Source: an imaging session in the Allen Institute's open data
# A motor cortex neuron that fired after the reward it was meant to earn

A mouse was offered water in exchange for the activity of one neuron in its motor cortex. It collected 139 rewards in 220 trials, and at one point won 51 in a row. Yet the neuron did little of the earning. Of its 24 large bursts during the task, 22 came after the water had arrived. The rewards came mostly from flicker in a dim optical signal, and they dwindled as that signal faded.

The session therefore shows a patch of cortex receiving water that it had little part in obtaining. Its cells showed little detectable activity while the mouse waited. Some became active as licking began and others as it stopped, and whatever activity remained was cut off when the next trial began.

## The cells and the task

The 19 cells lay about 125 micrometres deep in primary motor cortex, in upper layer 2/3, in a four-month-old male mouse. The animal made the red calcium indicator jRGECO1a under the Thy1 promoter, so the cells were probably excitatory pyramidal neurons. In such mice a calcium signal falls by half in 110 to 180 milliseconds (Dana et al., 2018, PLoS One). The listed laser wavelength, 920 nanometres, suits this indicator poorly and, if correct, may explain the weak signals. The mouse was also prepared for labelling noradrenaline neurons, but nothing identifies any of these signals as coming from them. Its earlier training is unknown.

One cell, the conditioned neuron, controlled a water spout. Each trial opened with a tone and the spout withdrawn. Whenever the cell's brightness, read 19 times a second, passed a threshold, the spout could step closer. Nine steps within ten seconds brought it into position, and a lick then released water. The next trial began at least four seconds later, and later still if the cell kept crossing its threshold. A first block of 79 trials was followed by a two-minute pause, a 10% lowering of the threshold, and 141 more trials.

In other mice, carrying the green indicator GCaMP6s, this task is learned within tens of trials. The conditioned neuron becomes more active than its neighbours, and its brief bursts sweep the spout in just before the reward (Daie et al., 2026, bioRxiv preprint). Little of that happened here.

Below, activity is given as a percentage above a cell's resting brightness at that point in the session. A calcium event is a rise of at least five times the noise, over about a third of a second. For a typical cell that means brightening by more than 40%, so light firing went uncounted.

## The conditioned neuron burst about three seconds too late

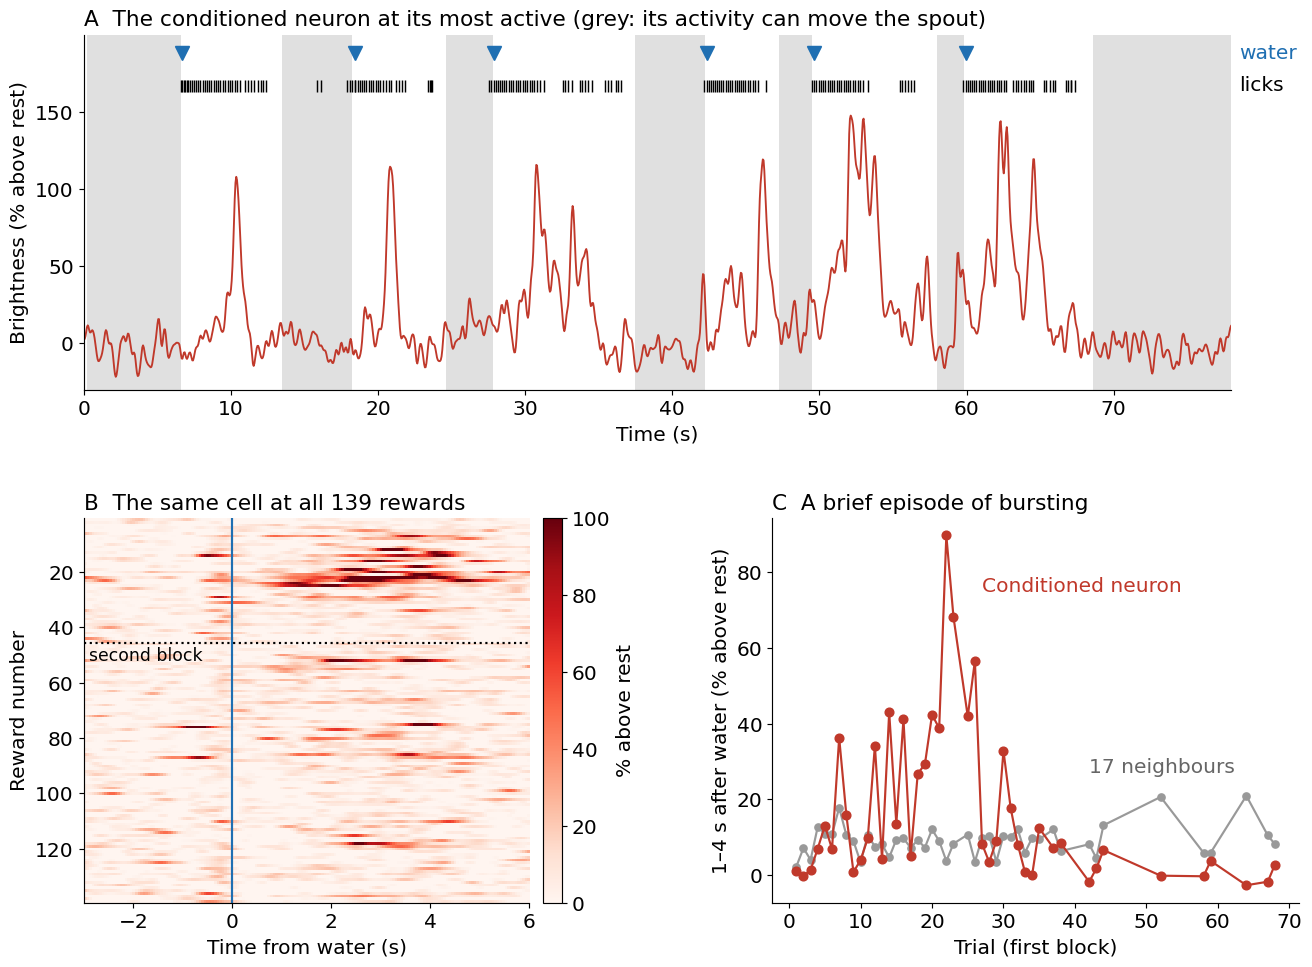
The conditioned neuron could fire hard. Its large bursts, those at least ten times the noise, typically doubled its brightness and lasted 0.6 seconds at half height. But only two of the 24 peaked while the spout could be moved. The other 22 peaked a median of 3.3 seconds after water (panels A and B). Bursts were commonest when rewards were frequent, and they lengthened the wait between trials, so about 13 would have landed there by chance. Even so, 17 fell within a fixed four seconds after water, twice the number expected. Smaller events were less lopsided. About a third of all the cell's events came while the spout could move, at 1.4 a minute, three times the rate of a typical neighbour.

The start of a trial did not recruit the cell. After unrewarded trials, when no drinking activity lingered, its brightness changed by about −1% following the tone. Its activity early in the trial showed no upward trend over the first 40 trials or the whole session. The faint stripe just before water in panel B is expected whatever the cell does, because a bright reading is what triggers the last step.

A burst that overlapped a trial could finish it almost at once. The three fastest trials took under 0.4 seconds, against several seconds for most, and in each the cell was already active as the trial began. The likeliest reading is that this neuron's strongest inputs were tied to drinking or to what follows it, and that the task never redirected them to the waiting period.

## Its bursting swelled for three minutes and then collapsed

The late bursts were not spread evenly (panel C). Over the first 11 trials the cell averaged 9% above rest in the period one to four seconds after water. In trials 12 to 26 it averaged 38%, reaching 90% on one trial. For the rest of the block it averaged 6%. Fourteen of its 24 large bursts fell in that stretch of under three minutes.

The swell was particular to this cell. Seventeen neighbours, leaving aside a strongly responsive drinking cell described below, averaged 9%, 8% and 10% over the same three periods. The mouse licked at nearly the same rate throughout. General arousal, faster licking and movement of the whole field are therefore poor explanations. The stretch was picked out after the fact, but none of 2,000 random reorderings of the rewards produced one as strong. Two unconditioned cells also had clear, smaller episodes of their own, so conditioning may not be needed for one.

Daie and colleagues found that learning raises the conditioned neuron's activity after reward as well as before it, which delays the next trial. Here the same rule stretched the delay from a median of 5.0 to 6.6 seconds, before it dropped to 4.2. One guess is that this was the beginning of learning, which lapsed because the bursts mostly postponed the next reward. Another is that the mouse briefly adopted a paw or face movement that this cell follows. The session cannot separate the two.

## Success followed the cell's resting brightness

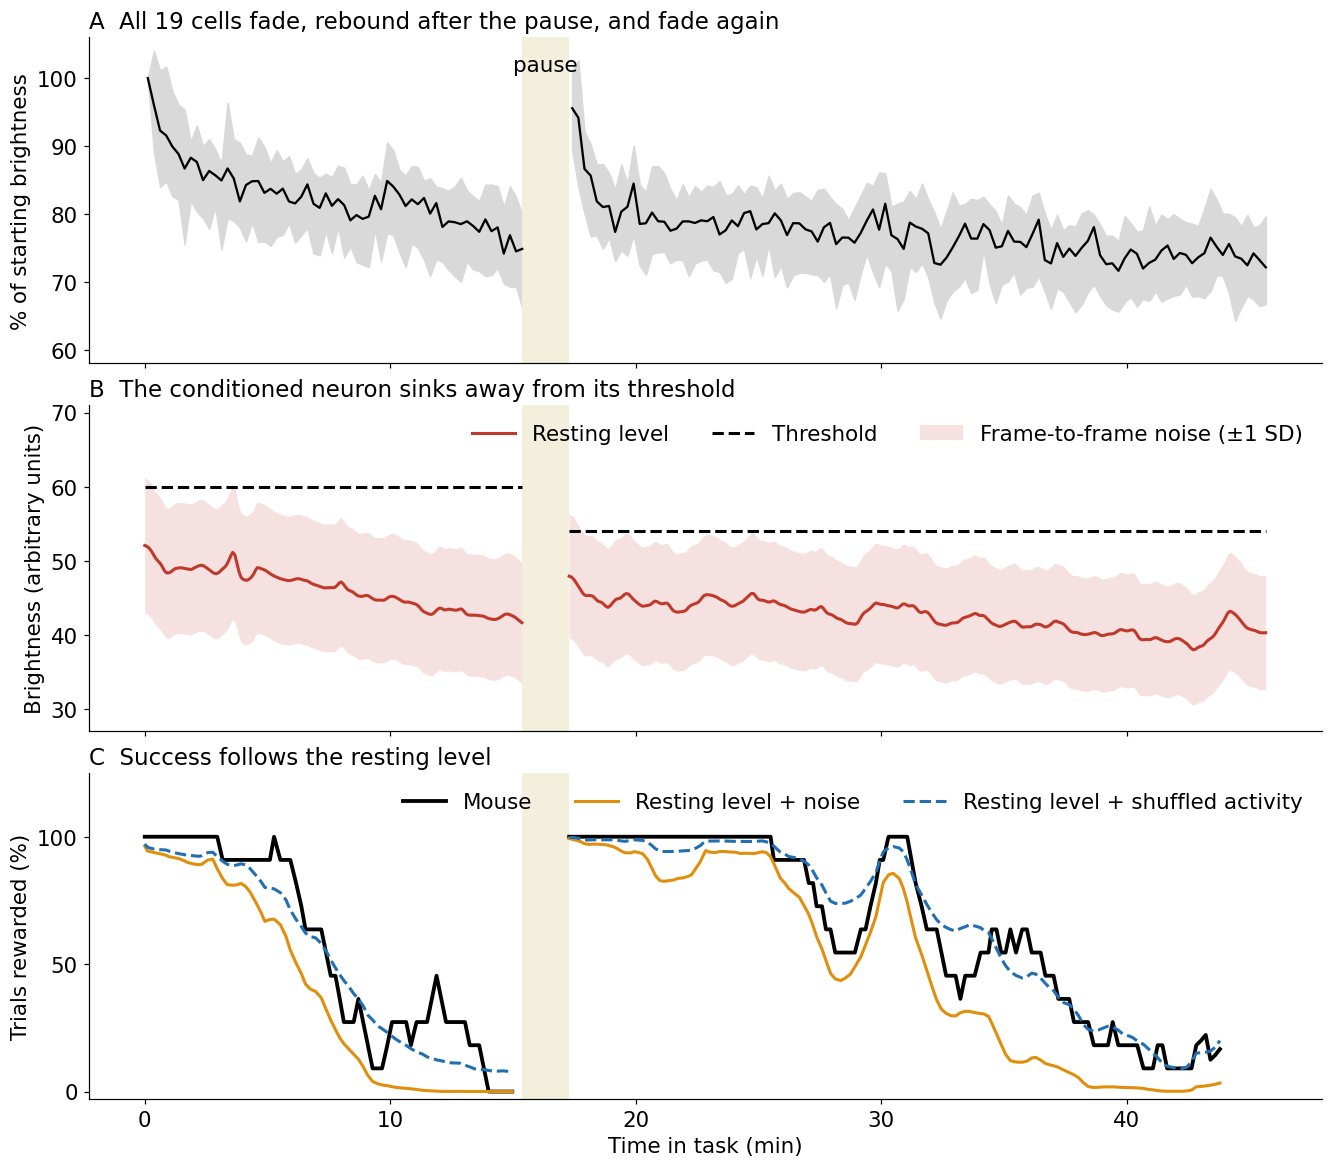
Each block began with near-perfect performance and ended in failure. In both, the mouse won all of the first 20 trials and 3 of the last 20 (panel C). This looks like an animal losing interest. Yet it collected the water every time the spout arrived, typically within 0.11 seconds.

What changed was the light coming from the cells. All 19 dimmed during the first block, by a median of 22% (panel A). The conditioned neuron dimmed by 19%, and so sank away from its fixed threshold (panel B). Its signal was also noisy, with successive readings scattering by about 18% of the resting level. When the threshold lay within 1.3 standard deviations of that noise above rest, the mouse won 78 of 78 trials. When the gap exceeded 1.9, it won 4 of 35.

Noise did most of the pushing. Of all threshold crossings during trials, 87% lasted a single reading. Only 10% of the spout's steps came during a detectable calcium event. A simulated cell with the same resting level, which includes any faint steady firing, and the same amount of noise earned about 104 rewards without a single burst. It also reproduced both collapses.

Photon noise is skewed towards bright readings, and allowing for that raised the total to about 120. Giving the simulated cell the real neuron's fluctuations, borrowed from randomly chosen trials, raised it to 138. Small real signals therefore helped a little, but they did not need to grow or shrink over the session to account for the performance. The recovery after the pause needs no learning either. With the original threshold, that simulated cell would have won about 10 trials of the second block, where the mouse won 94.

The dimming was probably optical, and it had two parts. One was fast and reversible. After the pause every cell was brighter again, by a median of 27%, although the focus had barely moved. The cells then faded anew, with a time constant of about 40 seconds, as in the first block. Blue light briefly brightens this indicator (Dana et al., 2016, eLife), so some switching driven by the infrared laser is one guess. Renewed arousal at the start of each block is another.

That fast phase was over well before the failures began. They followed a slower decline, probably bleaching combined with a creep in focus, which reached two to three micrometres in the first block. Near minute 30 the focus jumped back by about three micrometres and the conditioned neuron brightened by 6%. At about the same time, a run of 3 wins in 8 trials gave way to 15 in a row.

For the circuit, the consequence was a poor teaching signal. Reinforcement can single out a neuron only if reward depends on what that neuron does. Here water first arrived almost regardless of firing, and later became scarce for a reason the brain probably could not sense. That may be why no lasting control emerged, though one session cannot prove it.

## Some neighbours marked the start of licking and others its end

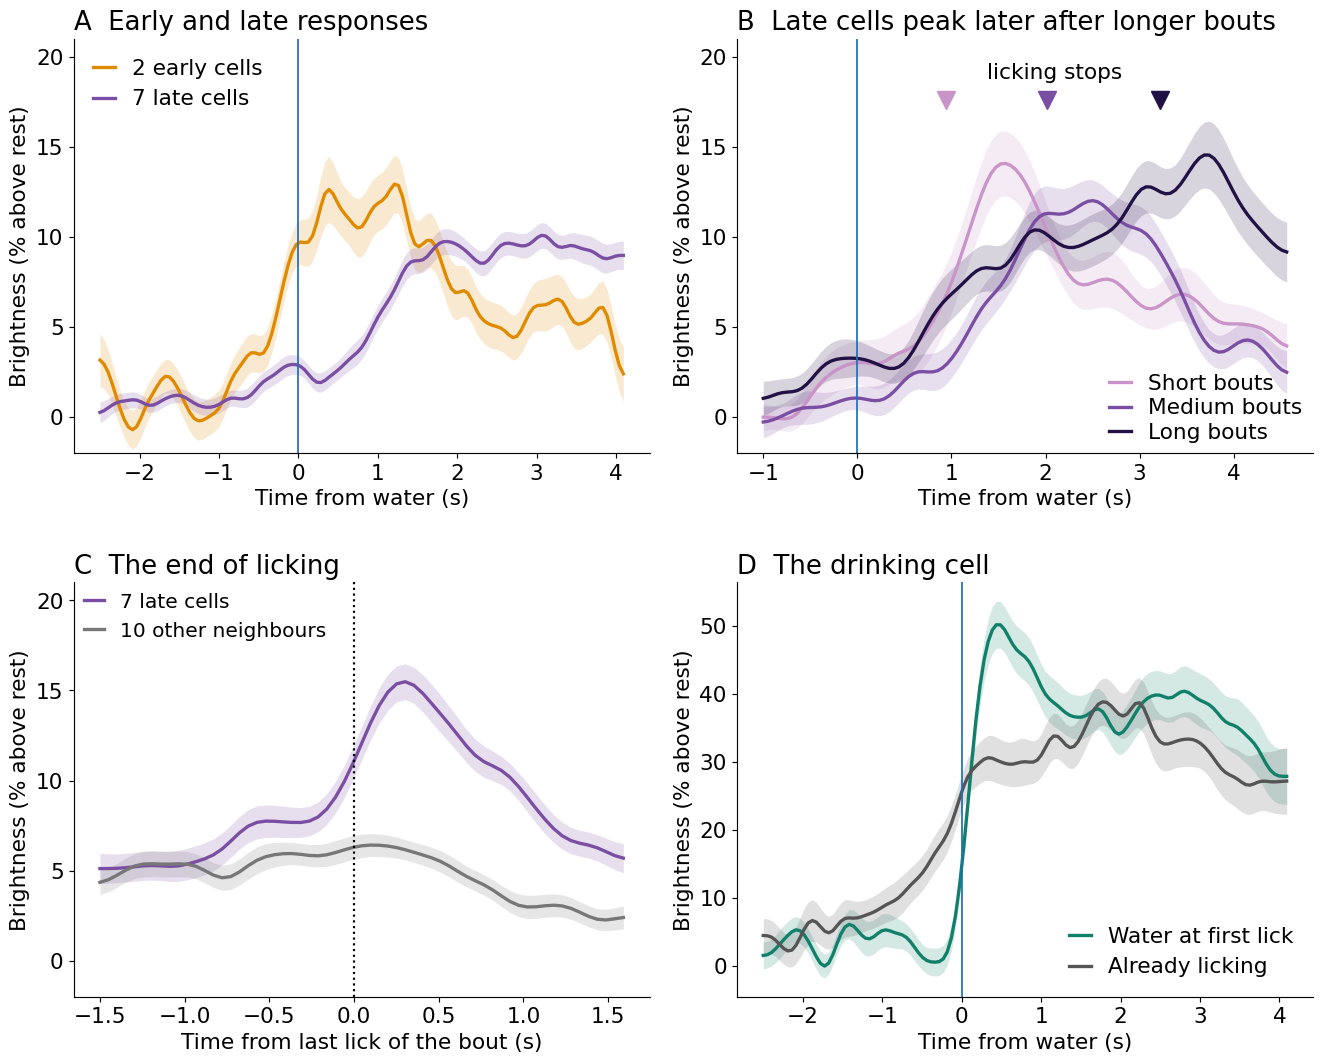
The conditioned neuron's preference for the time after water was typical of its neighbourhood. The average cell produced about 0.5 calcium events a minute while the mouse waited for the spout, and 3.6 a minute between water and the next trial. Seventeen of the 19 cells brightened after water by more than randomly shifted reward times could explain, with a median rise of about 6%.

Strong events were sparse. Typically 4 of the 19 cells produced one in the four seconds after water, and the median cell did so on one reward in five. Pairs of cells were only weakly alike from one half-second to the next, with a median correlation of 0.13, or 0.26 once measurement noise is discounted.

The cells had their own timing (panel A; shading shows the standard error). Two began rising just before water, as licking got under way, and declined within about two seconds. Eight, the conditioned neuron among them, were late, reaching half their response 0.6 to 1.6 seconds after water. Each cell's leaning towards early or late held across alternate rewards, with a correlation of 0.85.

The late cells' steady average conceals a link to the end of drinking. On 96 rewards the mouse paused or stopped licking before the spout withdrew. After bouts lasting about 0.9, 2.0 and 3.2 seconds, the seven unconditioned late cells peaked at 1.6, 2.5 and 3.7 seconds (panel B). They rose from 7% shortly before the last lick to 14% just after it, and fell back within a second and a half. Ten other neighbours showed no such jump (panel C). Four of the seven carried most of the effect, while the conditioned neuron's large bursts were only loosely tied to that moment.

These cells may follow swallowing, closing of the mouth or a change of posture as a bout ends. Pyramidal neurons in mouse motor cortex are known to respond to a new reward, although that response fades over a week of training (Lee et al., 2022, eLife). Here much of the apparent reward response kept time with the mouse's own licking.

Some of the shared rise is probably light from surrounding axons and dendrites. Only four cells clearly exceeded the response of the five weakest, so 17 is an upper estimate of the number that fired. A single background glow cannot, however, give different cells different timing. The brain also shifted sideways by about a micrometre during drinking, but allowing for this movement, sampled only once a second, removed at most 15% of the response.

## One cell followed licking at the rewarded spout

One neuron, the drinking cell, was far more dependable than the rest. It averaged 36% above rest after water, three times as much as the next cell, and produced an event on 84% of rewards. It depended on continued licking. About three seconds after water it stood at 43% if the mouse was still licking and 17% if it had stopped.

It was not simply counting licks. The mouse often touched the approaching spout before water was available. In 46 trials containing both kinds of licking, the cell stood at 11% during these dry licks and 34% during wet ones. The lick rates were close, at 6.1 and 6.6 a second.

Fresh water was not required, however. During dry licking the cell climbed to about 20% just before water came (panel D). And on 24 rewards the mouse paused, then licked again more than 3.5 seconds after water, when the drop was presumably gone. The cell stood at 47% during those licks. Since dry licks were made towards a more distant spout, it may follow the way the mouse licks a near one, or moisture left on the tip.

Its response also depended on what came just before. When water came with the first lick, the cell jumped to 46% within the first second. When the mouse was already licking, it reached only 28%. The difference survived allowance for lick count and time in the session, and was gone by about two seconds. A cell that responds more to less expected water would behave this way, but a sensory or motor input that adapts during dry licking is the more modest explanation.

## The next trial cut off the remaining activity

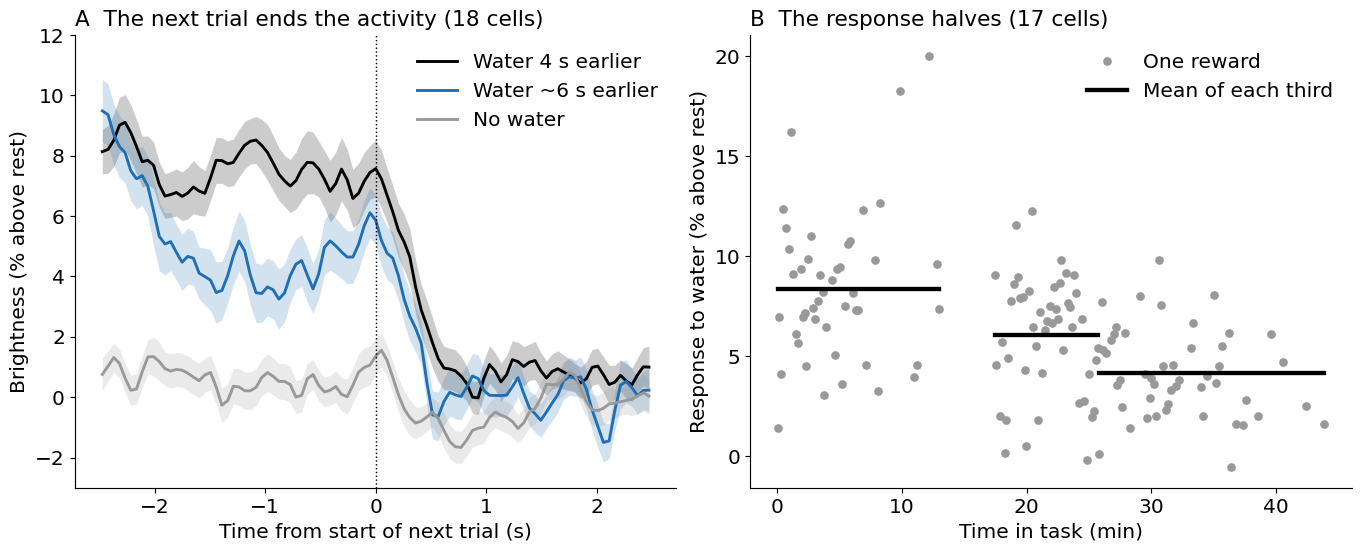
The activity after water partly ran down by itself, halving during longer waits. What remained disappeared in about half a second once the spout withdrew and the tone sounded (panel A). Across the 18 unconditioned cells, it fell from 5.9% just before the new trial to 0.3% just after. How much was left to cut off depended on the mouse. The cells stood at 10% if it was still licking near the end of the wait, but only 3% if it had stopped over a second and a half earlier.

Because the wait between trials varied, elapsed time can be told apart from the trial's start. The drop was similarly abrupt whether water had come four or about six seconds earlier. Five seconds after water, the cells stood at 0.9% if a new trial had begun and 6.0% if it had not. Longer waits tended to follow somewhat stronger responses, but that earlier difference was less than half as large. Even after unrewarded trials, the start of the next one brought a small dip of 1.4%.

The speed of the fall points to continuing activity being stopped, since a slowly clearing calcium signal could not vanish on cue, although a quick shift of the brain could contribute. The simplest mechanism is that withdrawing the spout ends the mouth and body movements that drive these cells. The tone might also recruit local inhibition. Tone and withdrawal came within a fifth of a second of each other, so their roles cannot be separated. Either way, this group of cells went quiet just as the task began asking one of them to fire.

## The response to water halved over three quarters of an hour

Across the first, middle and last thirds of the rewards, the 17 neighbours responded with 8.4%, 6.0% and 4.1% (panel B). The response held steady through the first block, and fell only after the pause. The decline was individually clear in 8 of the 19 cells, while several others barely changed. The drinking cell lost about a quarter, going from 44% to 34%.

Licking bouts shortened, but that does not explain the fall. Among rewards followed by nearly identical numbers of licks, the neighbours' response still fell from 8.5% to 3.7%. The mouse did become slower to take the water, from 0.09 to 0.19 seconds, as an animal growing less thirsty might. One guess is that the neighbours carry a signal that scales with thirst or arousal, while the drinking cell stays closer to the act of drinking.

Fading of the indicator remains an equal rival. Resting brightness fell only 10% between the first and last thirds, and the drinking cell shows that large signals could still be seen. But the neighbours' events during the waiting period also halved, from about 0.6 to 0.3 per cell per minute. The waning was therefore not specific to water.

## What this session can and cannot say

These are 19 hand-picked cells in one mouse on one day. Licking was the only bodily movement measured, so activity after water should not be equated with a code for reward.

Within those limits, two things are well supported. These upper-layer cells were organised around drinking, with different members following the start, the course and the end of licking. And the mouse's score, both its long winning streaks and its collapses, can be explained without any lasting change in the firing of the neuron it was supposed to control.

